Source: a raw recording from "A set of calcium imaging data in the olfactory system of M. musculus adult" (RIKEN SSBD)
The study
In vivo two-photon GCaMP imaging in adult mice, at sensory neurons, their axon terminals in glomeruli, and mitral/tufted cells. The collection was made to compare activity during nasal airflow (natural breathing, artificial sniffing or continuous flow) and during odors at several dilutions.

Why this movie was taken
It is one trial of a series with 'Hex' (hexanoic acid or hexanal, 1:100; inferred from the file label) under continuous or periodic airflow; this one is labelled continuous, though the odor itself may be pulsed. The target is mitral/tufted cells in the olfactory bulb (dendrites in glomeruli, inferred). GCaMP variant unknown. Both panels show the same 509 x 24 µm strip, 0.66 µm per pixel, enlarged 3x. Top: gray fluorescence, fixed contrast, lightly smoothed. Bottom: dF/F against the mean of 47-52 s, 4 µm blur: black no change, red +30%, yellow +80%, white +150% or more, blue -25%, cyan -50%. 207 frames, 0.106 s apart (each the mean of 3 scans), cover 47.0-68.8 s of a 76 s recording. Odor times are not recorded; onset near 54 s is inferred from other sampled trials of the series. No breathing trace, and no motion or bleaching correction; the detector offset is not subtracted, and small or early dF/F differences may be noise.

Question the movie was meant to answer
Does fluorescence along the strip change around the odor period under continuous airflow, and if so where, when and in which direction?

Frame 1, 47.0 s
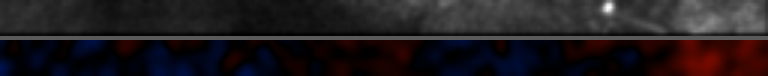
Mitral and tufted cells, the output neurons of the olfactory bulb, are resting or only weakly active here before the inferred odor onset. Each usually sends one apical dendrite into a glomerulus, where it branches into a tuft and receives glutamate from sensory axons that all express the same odorant receptor. Periglomerular and short-axon cells inhibit this exchange, so an odor can excite some glomeruli and suppress others. Spikes and synaptic input let calcium into the dendrites, and GCaMP brightens with it, reporting activity with a lag of tenths of a second. Airflow matters because sensory neurons can also respond to its mechanical force; continuous flow removes much of the sniff-locked rhythm, and the trial asks how the tufts answer hexanoic acid or hexanal without it.

The strip probably crosses several glomeruli: diffuse neuropil of unequal brightness, one compact bright spot with a thin process nearby, perhaps a cell body or a dendrite in cross-section, and a brighter patch at the end beyond them. That end patch sits about 10% above its own 47–52 s mean, and nowhere more than about 16%, which suggests spontaneous or airflow-driven calcium there, though drift or noise could contribute. Elsewhere the weak, patchy differences of both signs give no evidence of a coordinated response.

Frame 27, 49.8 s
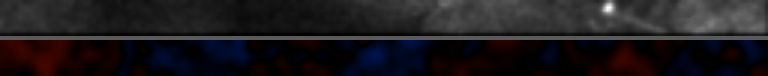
The mitral/tufted tufts in the end patch flicker on their own while the rest of the strip stays in an uncoordinated resting state, as expected if odor has not yet arrived. The patch's GCaMP fluorescence falls from about 10% above baseline to 5–10% below by 47.4–47.5 s, then lifts as a whole to about 9% above at 48.6 s and again at 49.1 s, each time sinking back below baseline within about 0.2 s. Such fast, repeated swings make slow drift an unlikely cause. They would fit short calcium transients, with calcium being cleared and GCaMP releasing it, after spontaneous or airflow-driven input to that glomerulus.

Elsewhere, weak increases in the neuropil before the bright spot around 48.0–48.8 s, and at the opposite, dim end at 49.8 s, are no larger than the ongoing flicker. No glomerular region holds a rise or a suppression, so this interval mainly sets the baseline against which an odor response can be judged.

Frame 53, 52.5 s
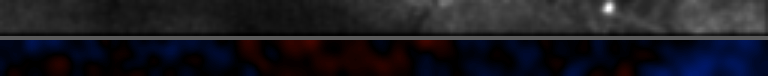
The mitral/tufted tufts in the end patch fire a run of brief, irregular calcium bursts, still before the inferred odor onset. Their GCaMP signal rises about 10–15% above baseline across the whole patch at 50.5 and 51.1 s, and about 10% at 51.9 and 52.2 s, mostly sinking below baseline in between. The structure of the tissue holds still, and the rises stop at the patch's anatomical edge, sparing the bright spot and its process. This argues against noise and movement, and supports the patch being one glomerulus.

In other work, tufts sharing a glomerulus synchronise through common sensory input, gap junctions and glutamate spillover; any of these could be acting here. Airflow is a likely trigger: in trials of this series with periodic flow, the same patch follows the airflow at about one cycle per 0.6 s before any odor response, so its sensory neurons are probably sensitive to flow. Under continuous flow no such regular beat appears, so small flow fluctuations, residual breathing or spontaneous firing could each time these bursts.

The mild dimming between bursts, including at 52.5 s, is probably not inhibition, because the bursts themselves raise the baseline mean. Elsewhere the neuropil only flickers.

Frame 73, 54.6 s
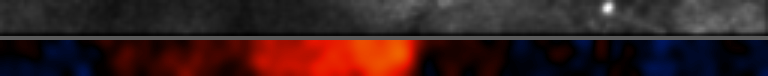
Mitral/tufted dendrites in the neuropil before the bright spot now begin a coordinated calcium rise, probably the start of the odor response. Their GCaMP fluorescence is still at baseline at 54.5 s but roughly 15–40% above it by 54.6 s across about 110 µm, close to a glomerulus's width, and highest toward the seam. The likely cause is glutamate from odor-activated sensory axons, which depolarises the tufts and opens NMDA receptors and voltage-gated calcium channels. The same region begins to respond at 54.5–54.6 s in three other trials of this odor, so a chance spontaneous burst is very unlikely.

The rise ends sharply at the seam with the next neuropil, as expected if tufts there receive a different receptor's input. Toward the dim end a much weaker rise of about 5–10% covers a further 85 µm or so; it may be a second, modestly driven glomerulus, though scattered light is not yet excluded.

The end patch fires another brief burst at 52.7 s, sinks to about 15% below baseline at 53.8 s and lifts slightly again at 54.1 s, all before this response. It does not join the rise, so its fluctuations probably have a separate drive.

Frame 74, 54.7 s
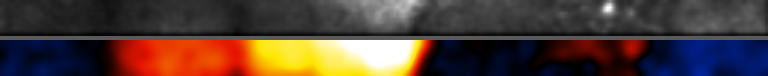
The mitral/tufted tufts escalate together, as if a barrage of sensory glutamate has pushed them into synchronous bursting. In about 0.1 s, GCaMP fluorescence in the strongly responding neuropil climbs from roughly 15–40% to 60–145% or more above baseline, highest beside the seam. Feed-forward input, amplified by glutamate spillover and dendritic calcium channels, could explain so steep a rise.

The weakly lit neighbour toward the dim end now stands about 30–40% above baseline across roughly 85 µm, with clear edges on both sides. It is probably a second glomerulus whose receptor is driven less strongly. Scattered light alone would not stop at such edges.

The neuropil beyond the seam stays near baseline, so the recruitment remains selective. Tissue around the bright spot shows a weak, patchy rise that needs to persist before it counts as a response. The end patch is about 10% below baseline, but since its bursts raised its baseline, this is not clear suppression.

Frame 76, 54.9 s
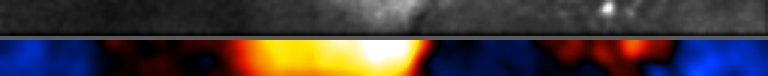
The two odor-recruited glomeruli now part ways: one set of mitral/tufted tufts stays strongly active while its neighbour shuts off. In the weaker glomerulus, GCaMP fluorescence drops from roughly 30–50% above baseline to near baseline within 0.2 s. The main glomerulus barely declines, staying about 80–150% above baseline and highest beside the seam. Such independent decay supports two glomeruli and argues further against scattered light.

So fast a fall suggests that calcium entry stopped abruptly, probably because sensory drive was brief or because periglomerular and short-axon cells inhibited the tufts. Intrinsic termination of a single burst is also possible.

The end patch and the dim end darken further, to about 10–20% below baseline. Suppression is now more plausible, though the raised baseline in the end patch and noise in the dim tissue still matter. The rise around the bright spot persists and reaches about 30–40% at the adjacent process, perhaps a dendrite being excited.

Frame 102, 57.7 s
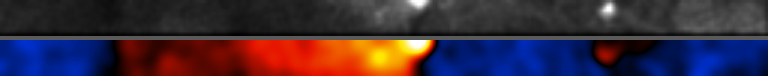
The recruited mitral/tufted tufts now follow a clock: the main glomerulus surges at 54.7, 55.4, 56.0, 56.6 and 57.2 s, one wave about every 0.61 s. Each crest averages about 105–120% above baseline and each trough about 25–40%, and at 57.7 s the next wave is just starting. The weaker glomerulus joins every wave, reaching about 45–50% and dropping to 5–10% below baseline between them, so its fall at 54.9 s was one trough. Shared timing with unequal depth points to a common external rhythm. No such beat is visible here before the response, and 0.6 s is the airflow period of this series' artificial sniffs, so the odor itself is probably delivered in pulses. Spontaneous breathing or bursting external tufted cells would be unlikely to keep so exact a period.

By 55.4 s, with the second wave, a compact structure at the seam lights up and stays bright through the troughs. It is probably a juxtaglomerular cell body, whose bulk clears calcium slowly, or a thick dendrite.

The neuropil beyond the seam drops to about 10% below baseline, and both ends of the strip to about 15–20%, within roughly half a second of the response starting, too fast for bleaching. Lateral inhibition, perhaps through short-axon cells, could do this; in other work strong lateral inhibition comes from only a few surrounding glomeruli (PMC6367436). The odor may instead reduce flow-driven sensory input. Near the bright spot, a weaker rise beats with the waves, delayed by one to three tenths of a second.

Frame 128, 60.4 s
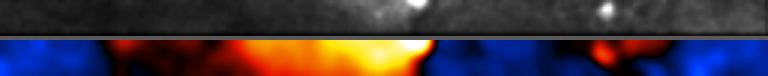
The recruited mitral/tufted tufts are still driven on the same clock several seconds into the response, so neither their input nor the local circuit has adapted much. The main glomerulus crests at 57.8, 58.4, 59.0, 59.6 and 60.2 s, each at about 105–115% above baseline, barely below the 118% reached early on, and falls to about 25–35% between crests. By 60.4 s it is already descending from the last of these. The weaker glomerulus reaches about 45–53% at every crest and then drops below baseline, falling sooner than its neighbour. Its timing shows no delay, so its smaller, shorter waves fit weaker sensory drive or stronger inhibition within the glomerulus.

The end patch stays about 10–23% below baseline, lifting slightly in many of the main glomerulus's troughs and reaching baseline for a moment at 59.5 s. Release from lateral inhibition between waves could explain this, but so could bursts of its own. The neuropil beyond the seam holds about 10% below, and the dim end about 15%. The process near the bright spot, and one side of the spot itself, brighten by about 20–40% shortly after each crest, probably sharing the excitatory drive through a slower path.

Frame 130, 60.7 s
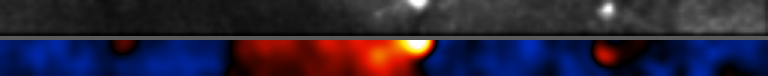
The recruited mitral/tufted tufts clear calcium quickly in the falling phase of the wave that crested at 60.2 s. GCaMP fluorescence across the main glomerulus drops from about 65% to 38% in 0.1 s and reaches about 20% above baseline by 60.7 s, the same pace as after earlier crests. Thin dendrites, with much membrane for their volume, could clear calcium this fast once each odor pulse ends or periglomerular inhibition arrives.

The compact structure at the seam outlasts the neuropil and stays near 130–145%, as a larger, slower-clearing compartment would. A smaller spot beside it falls from about 120% to 50%, nearly in step with its surroundings, so it is more likely a dendrite than a cell body.

The weaker glomerulus goes from slightly above baseline to about 10% below, the level it reaches in every trough; brief inhibition or loss of tonic input could cause this, and its repetition argues against drift. The end patch and the dim end recover partly, by about 5–10%, as the main glomerulus falls, consistent with released lateral inhibition but not proof of it.

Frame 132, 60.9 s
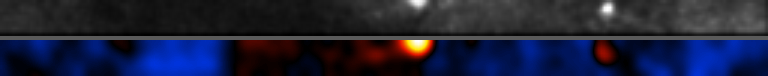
The recruited mitral/tufted tufts miss a beat: the next wave was due at about 60.8 s, but their calcium keeps falling, so the pulsed drive has probably ended after ten waves. GCaMP fluorescence in the main glomerulus drops from about 20% to 3% above baseline, as calcium extrusion finishes the job.

The smaller spot beside the seam falls too, from around 50% to about 12%, as expected of a dendrite. The compact structure at the seam has fallen only to about 110%, so it is clearing calcium slowly or still firing a little.

The weaker glomerulus sinks to about 15% below baseline, deeper than its troughs between waves. Bleaching would not act in 0.2 s, so this dip probably reflects inhibition or withdrawal of tonic, perhaps airflow-driven, input. The dim end meanwhile recovers from about 11% to 6% below baseline, as if its suppression ends with the excitation of its neighbours. The end patch shows no such steady recovery, so release from lateral inhibition does not account for all of the quieter tissue.

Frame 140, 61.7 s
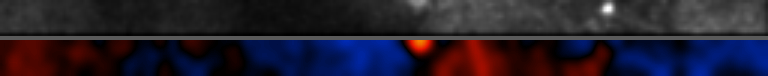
Mitral/tufted dendrites in the neuropil beyond the seam, low throughout the response, now take in calcium just as the main glomerulus falls silent. Their GCaMP fluorescence jumps from about 10% below baseline to 10–25% above between 61.0 and 61.2 s, then holds, strongest along streaks that look like individual dendrites. This strengthens the lateral-inhibition reading: inhibition driven by the main glomerulus may have lifted, allowing rebound. An odor-offset response, or a small shift in focal depth bringing other dendrites into view, could also explain so abrupt and streaky a change.

The main glomerulus settles about 10–15% below baseline, perhaps inhibited or deprived of tonic drive. The compact structure at the seam decays smoothly from near 150% to about 40–50%, so its firing has probably stopped and its larger volume is clearing calcium slowly, as in a cell body or thick dendrite.

The weaker glomerulus recovers toward baseline by 61.7 s, which argues against drift causing its dip. The dim end rises weakly; the end patch stays low.

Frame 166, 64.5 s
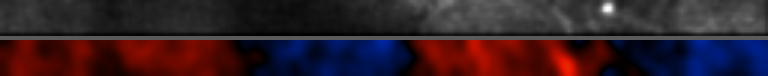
The mitral/tufted dendrites settle into a slower, weaker redistribution of activity, with no further odor-driven waves. Beyond the seam, their GCaMP signal builds from about 10% to 20% above baseline by 63.1 s, with streaks near 30%, and then holds, fluctuating between about 12% and 20%. So lasting an elevation fits a long odor-offset response or rebound from inhibition; a lasting change in focal depth cannot be ruled out, although the tissue hardly moves sideways. An oblique process near the bright spot strengthens from 62.2 s, reaches about 25–35% by 63.5 s and stays high. It is probably a separately excited dendrite, although its clearer outline means slight movement into focus could contribute.

The main glomerulus eases from about 12% to 6% below baseline, while the weaker one and the dim end rise to about 10–13% above. Opposite signs across a sharp border argue against uniform bleaching and suggest glomerulus-specific suppression and excitation. The compact seam structure fades nearly into its surroundings by about 62.2 s, completing its slow calcium clearance. The end patch stays mostly low, with brief returns to about baseline near 62 s and slightly above at 64.1 s.

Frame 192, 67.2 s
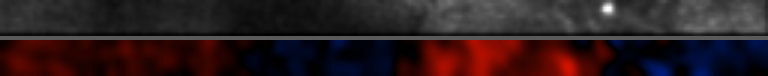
The mitral/tufted tufts in the end patch regain brief bursting of the kind seen before the odor response. Their GCaMP signal lifts to about 6% above baseline at 65.0 s, sinks to 10–15% below around 65.6 and 66.4 s, reaches about 12% above across the patch at 66.8 s, and is slightly below again by 67.2 s. Stopping at the patch's edge, as before, this again looks like one glomerulus with its own drive. Its low signal during the response was therefore at least partly reversible, perhaps because inhibition has eased, which bleaching would not explain.

Beyond the seam, the dendrites stay about 12–20% above baseline, higher along single streaks, and the oblique process also remains high. So sustained an elevation fits a long odor-offset response or a lasting focal shift better than a brief rebound.

The main glomerulus climbs from about 6% to 2% below baseline, probably as suppression fades. The weaker glomerulus and dim end ease from about 10–13% to 6–7% above baseline.

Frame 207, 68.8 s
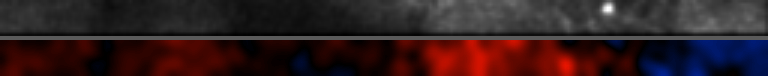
The tufts that answered the putative odor return to rest, while the end patch keeps its own irregular rhythm. The main glomerulus's GCaMP signal rises from about 2% below baseline to baseline or just above by 68.8 s, so its suppression or loss of tonic drive was reversible and not simply bleaching. The end patch lifts to about 7% above baseline at 67.4 s, falls to about 6% below at 68.0 s, bursts to 11% above at 68.3 s, and sinks to about 7% below by 68.8 s. This fits an independent spontaneous or airflow-driven input.

Beyond the seam, the dendrites and the oblique process hold at about 10–25%, but dip together at 67.8 and 68.6 s, the second time to about 7–13%, and recover within a few tenths of a second. Slight movement could cause this, and the process briefly looks less crisp; yet the tissue moves sideways by no more than about 0.2 µm. Shared fluctuation in their input is as likely, since the neuropil beyond the seam follows airflow closely in trials with periodic flow.

The weaker glomerulus and dim end stay about 5–8% above baseline.

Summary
Mitral and tufted cell tufts receive odor-driven glutamate within glomeruli, while local interneurons restrain them, and GCaMP reports the resulting dendritic calcium. Before the response, only the end patch burst, briefly and irregularly (for example at 48.6, 50.5, 51.1 and 52.7 s), probably from spontaneous or airflow-driven input. At 54.6 s the main glomerulus, about 110–120 µm wide, rose from baseline and averaged about 105% above it 0.1 s later. It then followed a clock: ten waves, one every 0.61 s, the last cresting at 60.2 s, with crests barely shrinking (118% to about 109%). A weaker neighbour joined every wave at about 40–50%, dropping near or below baseline in between. The neuropil beyond the seam fell about 10% below baseline and both ends of the strip about 15–20%. The eleventh wave did not come; calcium collapsed by 60.9 s, and the main glomerulus sank about 10% below baseline before recovering by 68.8 s. A compact structure at the seam took until about 62.2 s to clear its calcium, as a cell body or thick dendrite would. The neuropil beyond the seam jumped above baseline at 61.0–61.2 s and stayed there. The end patch again burst clearly at 66.8 and 68.3 s.

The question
Largely answered. Fluorescence clearly changes near the inferred odor period, and the change is local and has both signs. Two neighbouring glomeruli are excited in regular waves from 54.6 to 60.4 s; the neuropil beyond the seam and both ends of the strip are lowered over the same seconds; and after 61 s the signs largely reverse. A repeat trial and two periodic-airflow trials of the same odor show the same map, onset and reversal, so chance bursts, bleaching and random movement are poor explanations. A movement or focal shift repeated in every trial could still contribute to the small changes, above all beyond the seam and near the bright spot. Continuous flow mainly changes the background: under periodic flow the neuropil beyond the seam and the end patch follow the airflow before and after the odor response, whereas here they show no steady beat. Odor-valve and breathing records are missing, so the waves cannot be assigned to odor pulses for certain.

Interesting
1. The waves keep a 0.61 s period although the airflow is labelled continuous, and no such beat precedes or follows them. The odor itself was probably pulsed at the artificial-sniff period; confidence is high that the clock is external, moderate that it is the odor valve. Crests fell by less than 10% from early to late in both continuous trials, but by about 30–35% in both periodic ones, so airflow pattern may affect adaptation. Recording valve and nasal flow, with more trials in mixed order, would test both.

2. The neuropil beyond the seam is lowered during the waves and raised after them in all four trials, and in periodic trials its airflow rhythm shrinks during odor and returns afterwards. Lateral inhibition, or odor reducing flow-driven sensory input, followed by rebound or an odor-offset response, could explain this. Confidence is moderate, because a stereotyped focal shift remains possible. A calcium-independent red marker, imaging of the sensory terminals and silencing of short-axon cells would test it.

3. The seam structure decays with a time constant of about 0.6 s, against about 0.25 s in the surrounding tufts. Slow clearance in a juxtaglomerular cell body is likely, with moderate confidence, though continued firing is possible at first. A z-stack would identify it, and targeted electrical recording with imaging would show when its spikes stop.

